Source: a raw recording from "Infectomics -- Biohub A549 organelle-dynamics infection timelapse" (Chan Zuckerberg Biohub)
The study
Live A549 human lung adenocarcinoma cells carrying fluorescent reporters are imaged in 3D over time on Mantis, a combined label-free and light-sheet microscope. With this marker, 45 fields in five wells received dengue virus (MOI 5) and 9 fields in one well were left uninfected as controls.

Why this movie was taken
It is one field of that collection, made to follow organelles during infection, and was not chosen for what it shows. Left panel: fluorescence, green = SEC61B (endoplasmic reticulum), magenta = pAL40 (viral infection reporter). The record does not describe pAL40's design; from general knowledge, flavivirus sensors of this kind are anchored in the endoplasmic reticulum and move into the nucleus once the viral protease cuts them. Right panel: label-free phase, same field, one plane. There are 67 frames, 30 min apart, from 3 h to 36 h after infection (taking the archive's 'hours post perturbation' as the first frame), at 0.227 µm per pixel. Fluorescence is a projection that may not span the full cell depth, shown at gamma 0.7 with fixed contrast; the brightest parts can saturate. Bleaching, drift and focus are uncorrected. Fields of one well may overlap.

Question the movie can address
Do the distribution of the infection reporter, the endoplasmic reticulum and the cells' appearance change over time after dengue virus is added, and if so when and in which cells?

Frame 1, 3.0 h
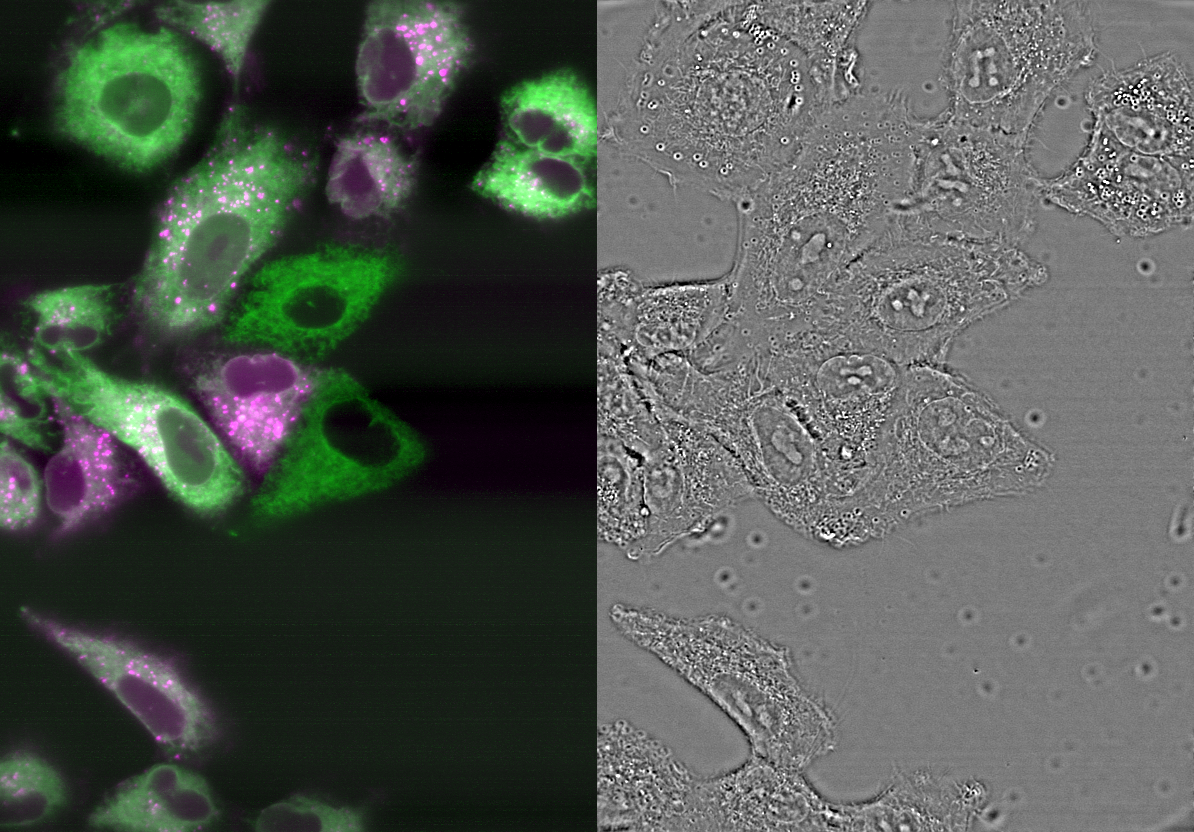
These A549 lung epithelial cells carry the endoplasmic reticulum that dengue virus will need: SEC61B, part of the translocon through which new proteins enter the ER, marks a fine cytoplasmic mesh continuous with the nuclear envelope. In dengue infection generally, virus enters by endocytosis, its RNA is translated at the ER into one polyprotein, and the viral NS2B-NS3 protease helps cut it while ER membranes are remodelled into replication sites. If pAL40 is a typical ER-anchored sensor, that protease would free its fluorescent part to enter the nucleus, so each cell's nuclear-to-cytoplasmic balance is what to follow.

At 3 h the cells look healthy: they are spread and attached, with intact nuclei and clear nucleoli in phase. Reporter expression is very uneven. Two neighbouring central cells show SEC61B but almost no pAL40, so they may be unable to report infection. Others hold pAL40 in a reticular haze and bright perinuclear puncta, possibly lysosomes or aggregates. Several nuclei already contain diffuse pAL40, notably in the puncta-rich cell touching those two. Viral protease is probably still scarce this early, so I read this as mostly baseline leak or uncleaved background; infection should be judged by a later rise within the same cell.

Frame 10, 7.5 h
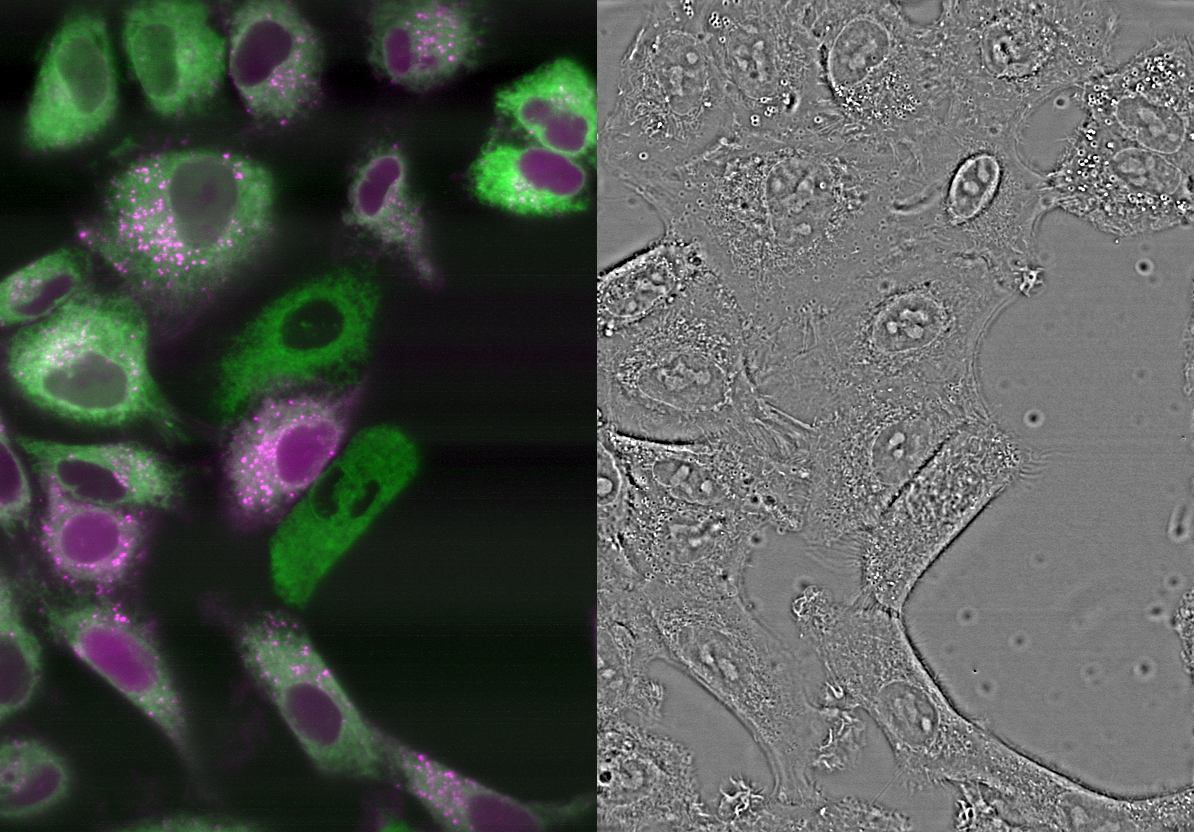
The infected culture is still growing and moving, while nuclear pAL40 starts to rise in a few cells. The elongated lower-left cell leads, its nuclear signal climbing gradually by nearly half between 3 and 7 h; the paired cells at the right edge brighten more modestly. The central puncta-rich cell stays level until 6.5 h and then gains about a quarter by 7.5 h, as its perinuclear clusters thin into scattered puncta, so sensor may be shifting from ER or puncta to nucleus, as early protease cleavage would produce. A published dengue sensor of this type began to move at about 8 h in U2OS cells (PMC9640912). Uninfected fields of this experiment also hold an occasional filled nucleus at this time, so I call this suggestive. The large, strongly SEC61B-positive cells show no such rise.

The round upper-left cell of 3 h is replaced by two smaller cells at 4 h, most likely daughters. By 7.5 h the lower pAL40-poor cell has narrowed, and its ER has entered the nuclear region around dark, chromosome-like masses, with nucleoli lost in phase. This is probably mitotic nuclear-envelope breakdown rather than viral damage. Cells from below have migrated into the gap.

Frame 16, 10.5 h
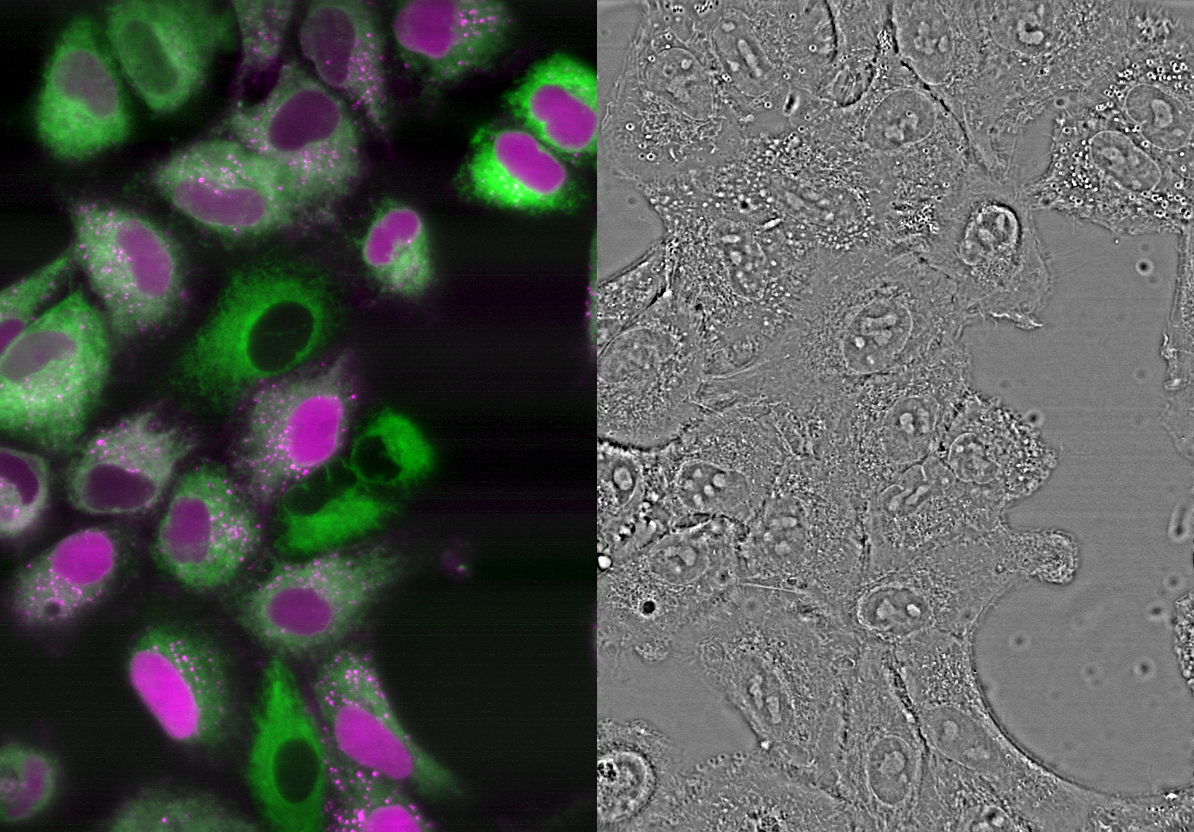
Nuclear pAL40 now climbs steeply in many cells, the pattern expected as translated dengue polyprotein supplies enough NS2B-NS3 to cut an ER-anchored sensor. The central cell, whose nuclear signal nearly doubles since 7.5 h, the paired right-edge cells and the elongated lower-left cell all brighten in the nucleus without dividing; in the central cell the perinuclear puncta fade too, supporting a shift of existing sensor. Some neighbours stay dim, so either infection is uneven or sensor supply is. About ten nuclei are now clearly filled, against none to three in uninfected fields at the same hour, so leak alone becomes less likely.

The mitosis inferred at 7.5 h is confirmed: that pAL40-poor cell splits by 8 h and its daughters respread by 8.5 h. ER strands then partition the lower daughter's nuclear area, suggesting a lobed or fragmented nucleus. The large puncta-rich cell above enters mitosis at 9 h and separates its chromosomes at 9.5 h. Its daughters' nuclei hold more pAL40 than hers did, but nuclear reassembly and smaller size could concentrate sensor, so this is weaker evidence than the rise in undivided cells.

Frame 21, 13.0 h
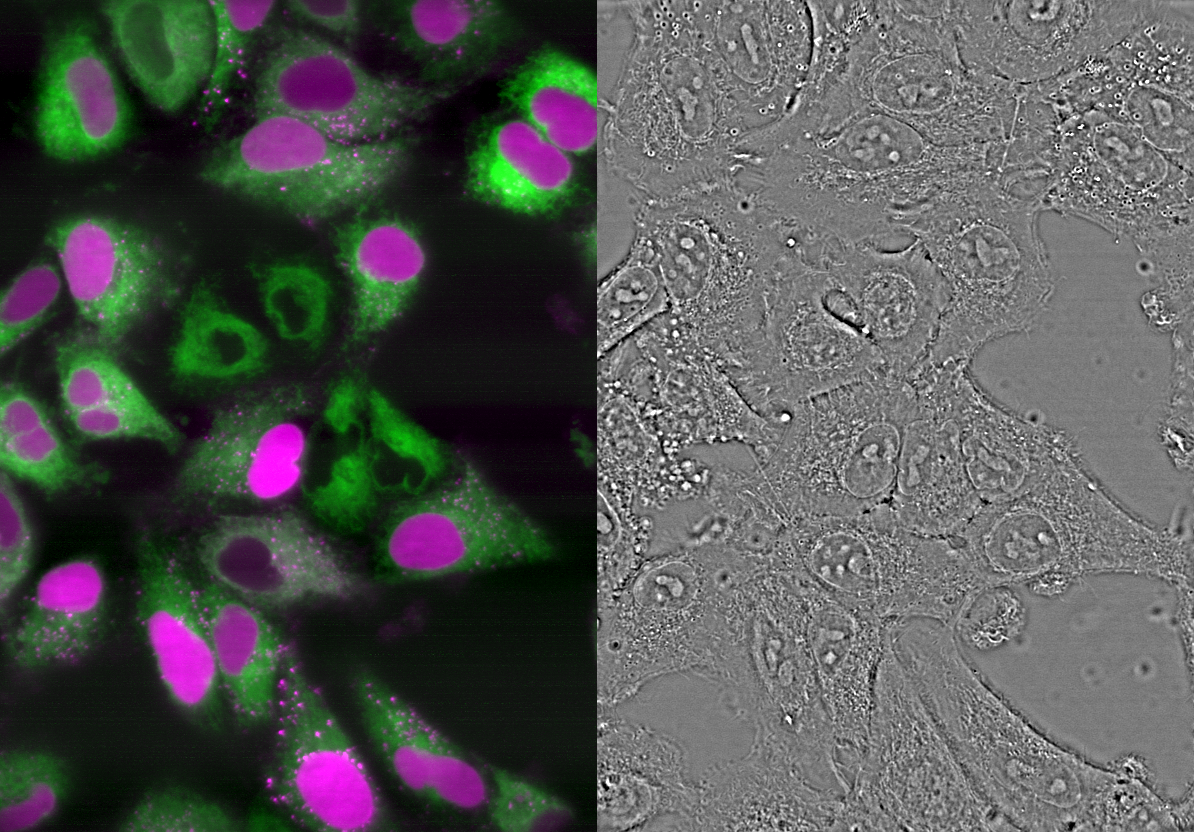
Sensor keeps shifting from cytoplasm to nucleus, cell by cell, consistent with accumulating dengue protease. The central cell's nucleus is now among the brightest while its cytoplasmic pAL40 haze and puncta fade, leaving mainly SEC61B; the cell migrating beneath it and one to its upper left follow the same course. Between them, a neighbour keeps obvious cytoplasmic pAL40 but a dark nucleus, so lack of sensor cannot explain its silence; it is probably uninfected or at an earlier stage.

Two more cells divide. The central pAL40-poor cell rounds on retraction fibres at 12.5 h and is two cells by 13 h, still without nuclear signal. A left-edge cell is cleaving at 12.5 h with pAL40 spread throughout; by 13 h its daughters hold it in lobed or paired nuclei. Such fast return suggests import of an existing soluble pool, so post-mitotic nuclear signal alone does not show new cleavage. Division continues, with no visible cell death.

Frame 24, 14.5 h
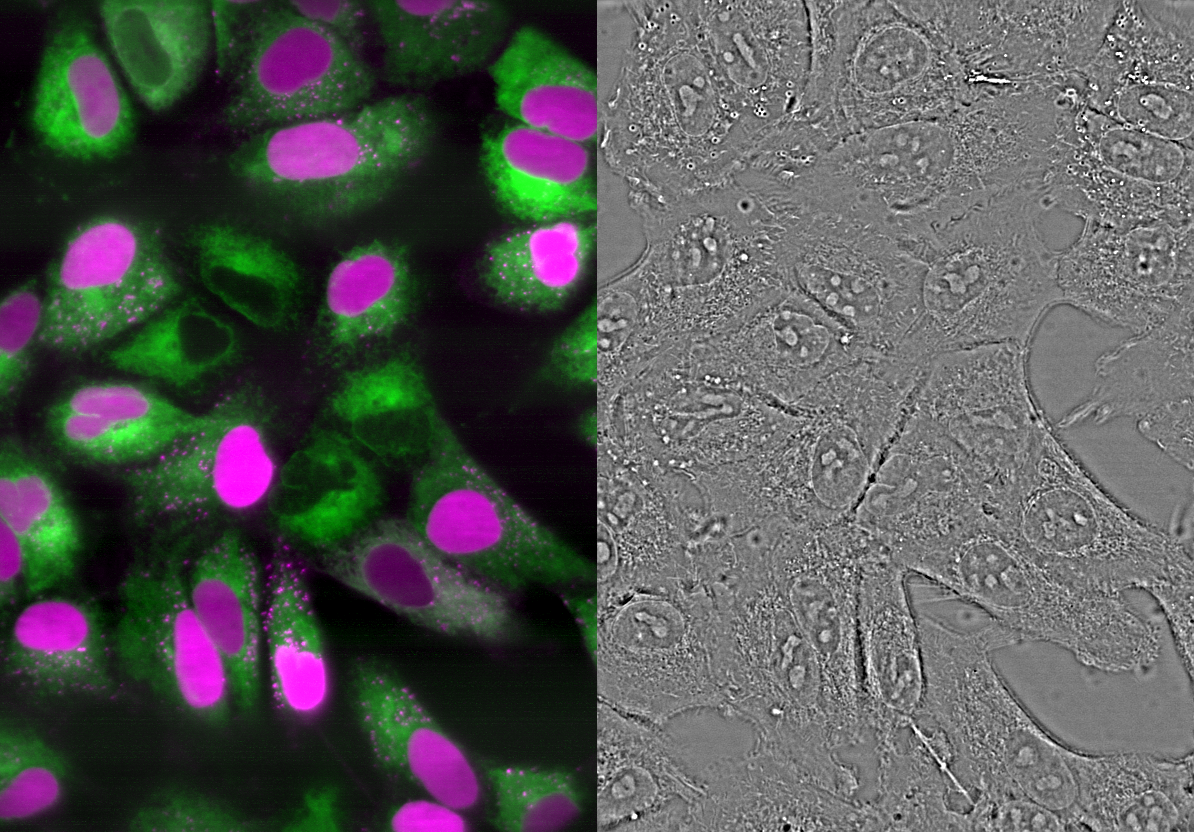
The cell that still lagged at 13 h is now joining the response. Beneath the pAL40-poor cells, its nucleus brightens gradually and without division, though its cytoplasmic haze remains. This makes an earlier stage of cleavage more likely than my alternative of no infection; haze-bearing cells in uninfected fields keep dark nuclei, so slow leak is unlikely. An undivided cell near the top is further along: its nucleus brightens as its haze thins. Unequal onset probably reflects differences in viral entry or replication, as well as sensor level.

The bright, puncta-rich cell at the bottom rounds at 13.5 h, with pAL40 released throughout it but the puncta intact. By 14 h two daughters have formed and pAL40 is strongly nuclear again; by 14.5 h one is elongated, trailing a thin strand toward its sister, probably an intercellular bridge. Strong nuclear reporter therefore does not prevent mitosis, and the surviving puncta look like a pool separate from the soluble one.

The pAL40-poor daughters respread with dark nuclei, and no death is visible.

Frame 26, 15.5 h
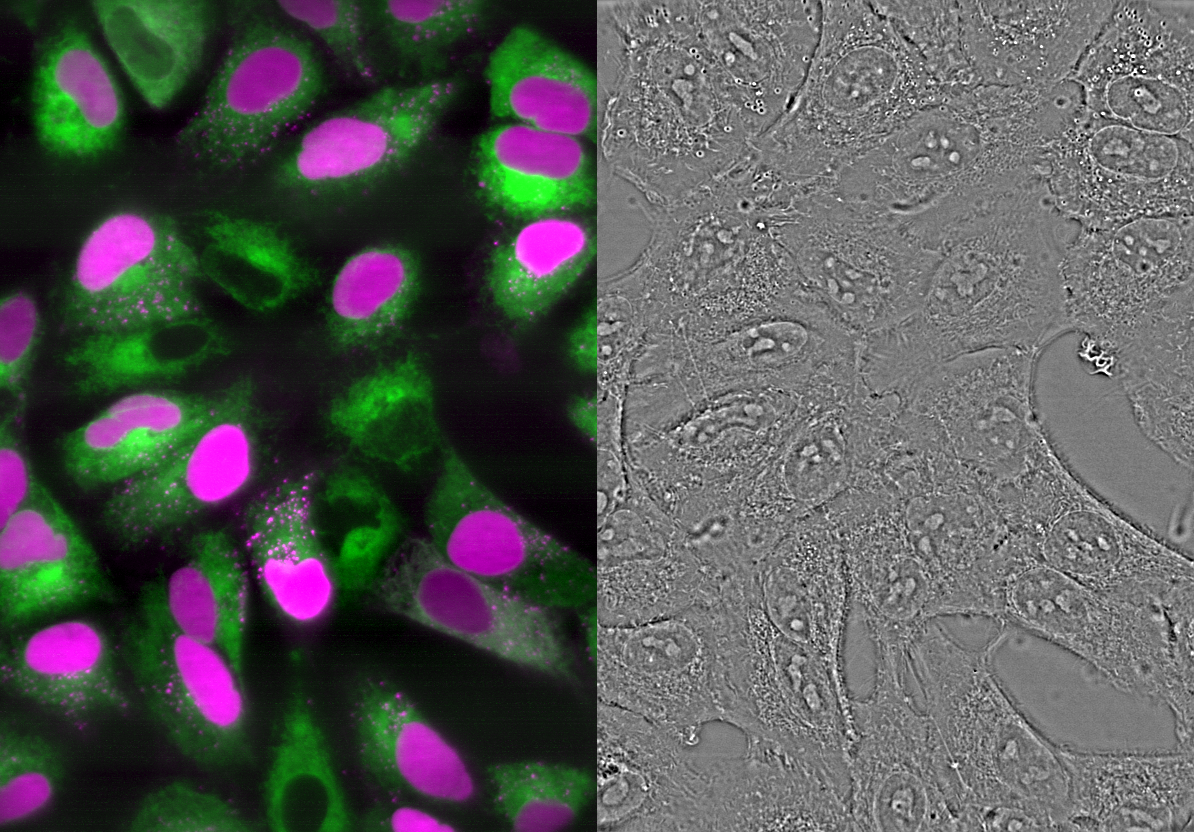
Sensor cleavage continues in the late responders while the cells move and reshape. Without dividing, the haze-rich cell's nucleus gains about a third in pAL40, still amid its reticular haze, and the upper of the two cells near the top gains about a quarter. Most other nuclei change little, and the brightest are too saturated to judge, so the culture is approaching a plateau cell by cell rather than together.

The elongated daughter of the 13.5 h division migrates toward the central cells, away from where its strand pointed. Its nucleus trails while its puncta lie ahead, probably because endolysosomes or aggregates are carried in the front cytoplasm of a polarised cell. Its rear leaves a fan of fibres at 15.0 h, and the strand no longer spans to the sister by 15.5 h. If it was an intercellular bridge it has probably severed, but a retraction fibre now seems equally likely. A pAL40-poor cell with a dark nucleus moves up into the space behind it.

In the central pAL40-poor cell, SEC61B-rich ER gathers in a nuclear concavity and then beside the nucleus. Since this cell recently divided and shows no nuclear sensor signal, abnormal post-mitotic nuclear shape is a safer reading than viral ER remodelling. No attached cell visibly dies.

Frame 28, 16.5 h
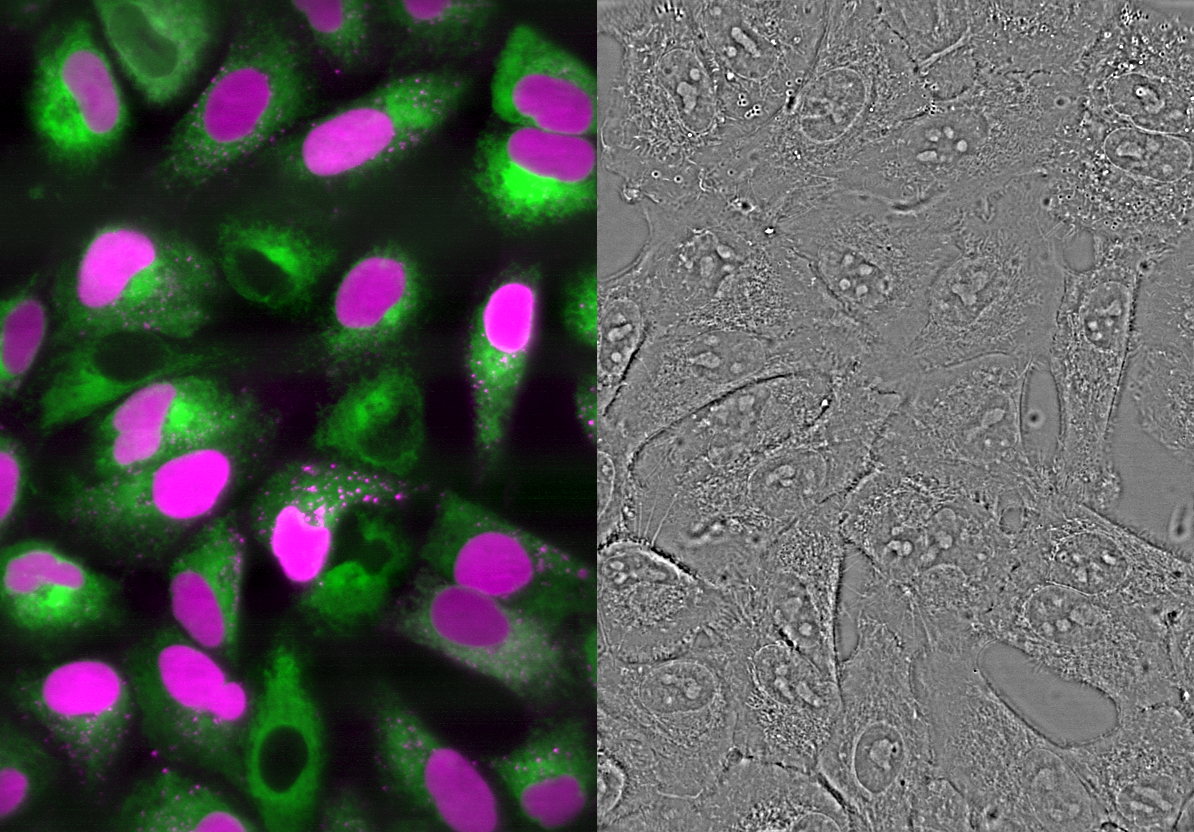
SEC61B-marked ER is gathering beside the nucleus in several cells that already hold nuclear pAL40, while sensor still moves in the slower cells: the haze-rich cell's nucleus gains roughly another 40 percent, and the lobed nucleus above the bright central cell about a tenth. In the upper-left bright cell and the lobed-nucleus cell, compact ER patches build up over the hour in nuclear concavities. Uninfected fields of this experiment rarely show such patches, and in other cells dengue, but not mock infection, brightened the perinuclear ER (PMC9640912), so viral reorganisation is likely. These cells are also changing shape, and a pAL40-poor cell showed similar, milder gathering, so a patch in one cell does not prove its infection.

Nuclear reporter does not stop migration: the bright cell below the right-edge pair narrows and crosses the cell-free gap, its puncta ahead of its nucleus. The elongated daughter bends its puncta-filled front around its pAL40-poor neighbour, and its nucleus follows, notched where puncta cluster, probably around the centrosome. A bright lower-left nucleus gains a side bulge, perhaps from mechanical deformation or a weak lamina.

The pAL40-poor nuclei stay dark; no attached cell visibly dies.

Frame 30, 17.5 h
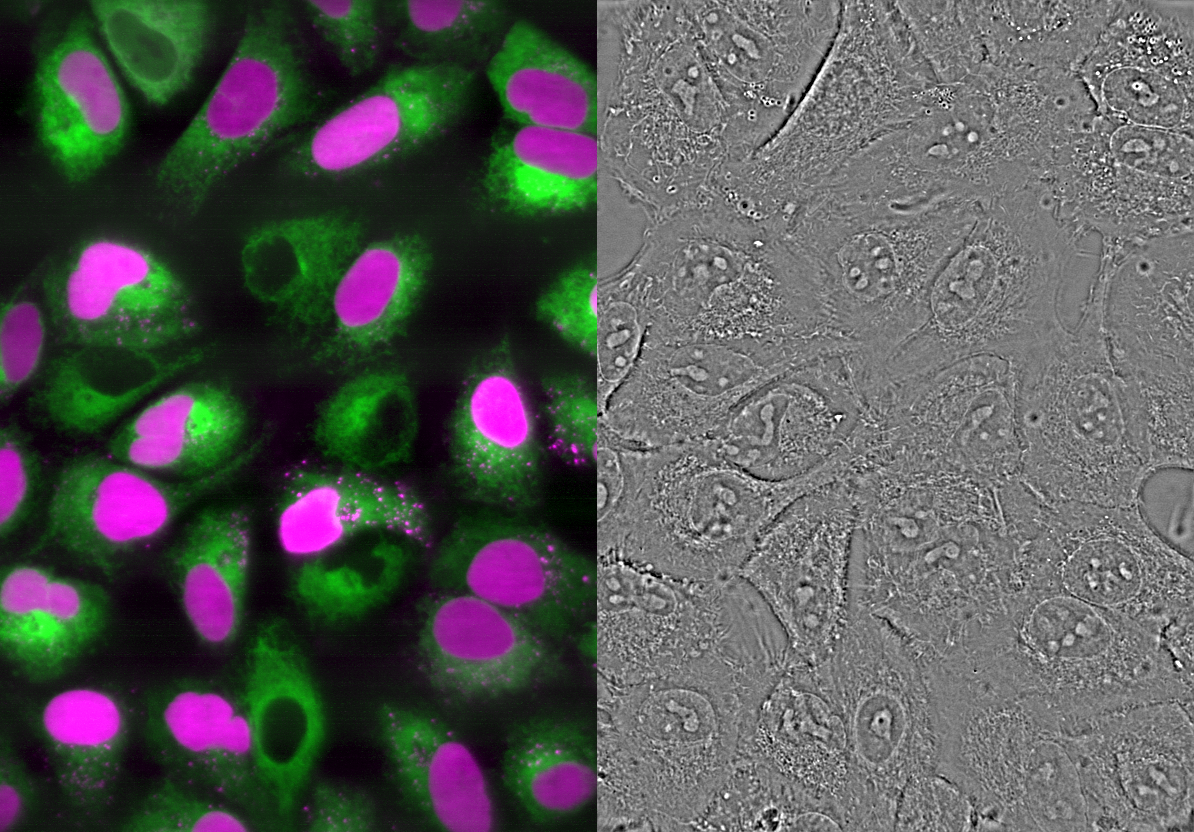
SEC61B-rich ER stays concentrated beside several reporter-positive nuclei, while nuclear pAL40 levels off in most cells and still climbs in the slower ones. In the lobed-nucleus cell the patch stays compact as the cell becomes more rounded in outline, its nuclear sensor rises by about a tenth, and by 17.5 h small SEC61B-free spots lie within the patch, perhaps vesicles or lipid droplets. In the upper pAL40-poor cell, by contrast, gathered ER disperses as the nucleus becomes rounder, so that episode fits reversible shape change. The patch in the upper-left bright cell also shrinks, so compaction associated with infection is not fixed either.

The haze-rich lower-right cell loses cytoplasmic pAL40 while its nuclear signal rises by about a fifth and its nucleus enlarges. Opposite changes in the two compartments, without division, are what cleavage and import should give; redistribution or thickness alone explains them less well.

Motility remains vigorous. The bright migrating cell shortens and respreads as neighbours close two gaps, and the bright central cell pulls away from the lobed-nucleus cell. The bulged lower-left nucleus retains its pAL40, giving no sign of major envelope rupture. No division or death is visible.

